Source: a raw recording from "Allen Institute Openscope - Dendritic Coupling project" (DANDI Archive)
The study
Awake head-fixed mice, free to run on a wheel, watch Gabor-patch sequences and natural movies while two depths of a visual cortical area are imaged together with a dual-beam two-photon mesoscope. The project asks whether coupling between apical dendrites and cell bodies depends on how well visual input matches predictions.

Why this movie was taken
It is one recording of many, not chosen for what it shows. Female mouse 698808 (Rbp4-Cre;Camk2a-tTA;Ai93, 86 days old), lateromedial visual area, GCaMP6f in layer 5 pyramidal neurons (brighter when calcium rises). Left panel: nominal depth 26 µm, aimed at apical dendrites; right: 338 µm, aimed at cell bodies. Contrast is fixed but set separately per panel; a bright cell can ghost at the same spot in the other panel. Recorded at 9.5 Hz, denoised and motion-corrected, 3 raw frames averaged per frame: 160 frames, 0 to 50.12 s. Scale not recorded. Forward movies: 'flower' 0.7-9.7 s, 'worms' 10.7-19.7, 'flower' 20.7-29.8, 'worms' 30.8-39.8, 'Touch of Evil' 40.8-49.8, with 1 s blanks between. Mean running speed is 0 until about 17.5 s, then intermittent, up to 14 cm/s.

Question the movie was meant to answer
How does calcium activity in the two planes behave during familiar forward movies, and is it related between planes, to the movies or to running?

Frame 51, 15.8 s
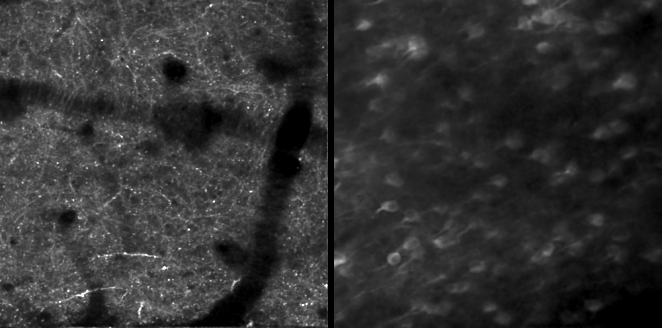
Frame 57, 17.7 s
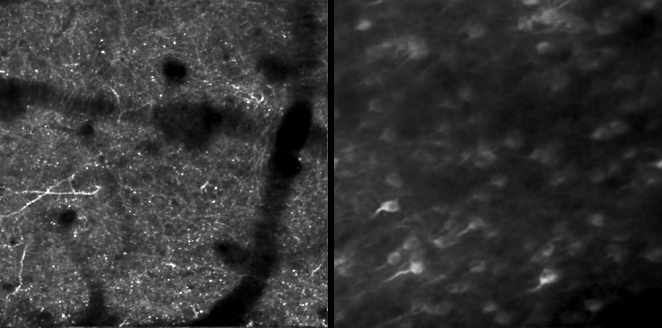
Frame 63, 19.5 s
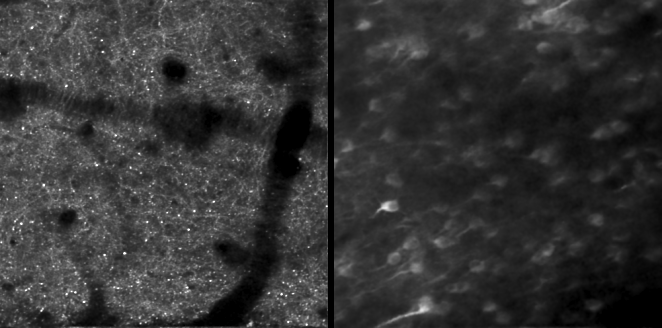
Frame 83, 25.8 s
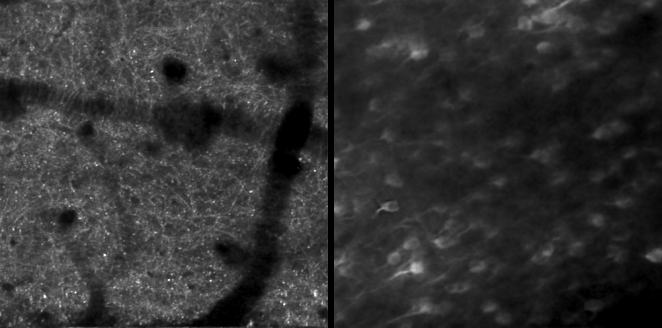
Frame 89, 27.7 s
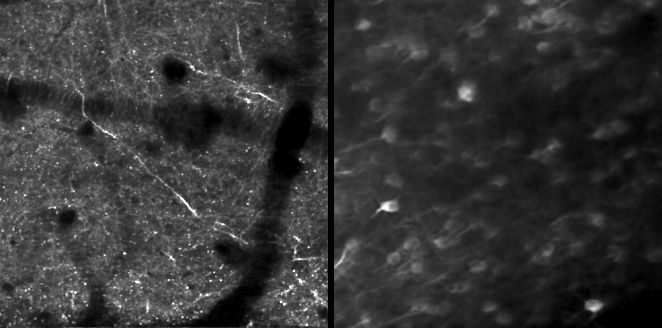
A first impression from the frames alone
Two fixed layer 1 groups each fire twice, about 20 s apart, in reversed order. Seen: the same separated stretches load together at 15.4 and again at 38.5 s, and a second set does so at 17.7 and again at 37.8 s. The first time the near-parallel group leads by about 2.3 s; the second time it follows by about 0.7 s. Known: tuft branches of one layer 5 cell usually share calcium events. Inference: each group is one functional unit (a tuft, an axon arbour or tightly co-driven cells), and the two units are recruited independently, not as steps of one fixed sequence. The near-parallel group fired with the mouse still and again during the running period, so neither movement nor one scene is enough to set its timing.

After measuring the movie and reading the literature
Two dendrite groups each light twice, order reversed
In the top layer of a mouse visual area, two sets of thin nerve branches each flashed as a unit twice, 20 to 23 seconds apart and in opposite order; the simplest reading, not proved here, is that each set is mainly the upper branches of one cell.

What could not be tested comes first. Whether each group is one cell needs a volume stack; whether timing follows the film or arousal needs the full session and pupil. Neither was available.

Layer 1 holds the top branches (tufts) of layer 5 pyramidal cells, and a thin optical plane cuts a tuft into separate pieces. When the cell has a large calcium event, its pieces should light together. That is what the movie shows, twice, for two groups. Group A peaks at 15.45 and 38.46 s, group B at 17.65 and 37.83 s. Six of 7 A pieces return, all with no other event. Fifteen of 17 B pieces return, but only 8 with no other event, so B as seen includes fragments of other units. Order reverses in 48 of 48 clean piece pairs, but this is one pair of groups and one reversal. Most other piece-rich frames have no comparably exact repeat. Drift, duplicate frames and saturation do not explain it, and averaging three raw frames cannot create or reverse lags of 0.8 and 2.2 s.

The likely explanation is ordinary. Piece correlations of 0.88-0.96 match the 0.92 reported for traced sibling tuft branches in V1, and the event rate is near that of layer 5 tufts in barrel cortex. I infer that each group's core is mainly one cell's tuft. A deep cell body at the field edge shares both B events and no others, but the evidence is two events without a traced trunk. A has no such partner.

Several results went against a stronger story. The same field was imaged in two later sessions of this mouse, but neither group was found in either, perhaps because the layer 1 plane was shallower. The jitter test on segment counts did not settle A. Both groups fire during 'worms', and B fires 6.75 and 6.64 s after its start while A fires at 4.5 and 7.5 s, so the reversal is mostly A moving. The first reader missed this. Scene drive of B is open, but a match that close has a probability of about 0.22 among the seven intervals examined, and film locking was inconsistent across movies. Recorded running does not set A's first event, which precedes it; arousal may contribute.

Independent recruitment therefore means only that order and interval were not fixed in this one pair. Known tuft behaviour covers it (nearest paper PMC6974354), and no report of this dataset was found.

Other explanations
1) B tied to a 'worms' scene (about 30%; compatible with the tuft reading). For: 6.75 and 6.64 s after film start, against 4.5 and 7.5 s for A. Layer 1 same-movie similarity peaks at zero lag in this movie (worms 0.17, flower 0.10, different films at most 0.07; worms 0.16 without B pixels). Against: under a uniform-time null a match within 0.16 s has p 0.035 for one pair, 0.07 for either of two groups and 0.22 among the seven intervals looked at. B not found in the two 'worms' runs of rec_15985753, where layer 1 same-film similarity was -0.02 for worms (0.09 for Touch of Evil). Different-film pairs reach 0.16-0.21 in two other movies.
2) Several co-driven cells or an axon arbour (about 20%). For: Rbp4 cells have layer 1 axon (general knowledge); B's mixed pieces. Against: near-identical traces over separated smooth stretches. Not separable without tracing.
3) Arousal or running as a contributor (about 30%). For: layer 1 brightness steps up at about 15 and 34.5 s, and nearly all bright layer 1 events follow 15 s. Against as sole cause: A's first event precedes recorded running; both groups are silent in most of the later active period. Pupil not available.
4) Chance overlap of unrelated branches: about 5% for the cores, likely for the extra-event B pieces.
5) Motion, crosstalk, duplicated frames, denoising or averaging: about 2% for the events.

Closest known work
Nearest: PMC6974354 (opened, passages): V1 layer 5 tufts, sibling branches r=0.92, a branch of another cell does not follow, branch-specific events rare. Same: pieces of a group fire together, groups differ. Differs: sparse label with tracing, darkness and gratings.
PMC11677229 (opened, passages): barrel cortex layer 5 tufts separated by clustering co-active pixels, over 100 um wide, 2.65-3.66 events per min. Same reading method. Differs: area and task.
PMC10860604 (opened, passages): same programme, no tuft grouping seen.
PMC10192216, PMC13537764, PMC7001879: abstracts only, not opened.
Left as new: only this example in area LM with films. No paper on tuft timing across film repeats was found, a weak search result.

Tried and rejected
Finding A and B again in the same mouse: 0 of 2 sessions (an earlier run, a check, gave no output). Film locking as a rule: inconsistent in the four film movies. B's film match as significant: p 0.22 after counting intervals. Deep partner for A: none (a first null in a check returned NaN and was redone). Jitter count for A: not decisive. Drift, duplicates, saturation: excluded.

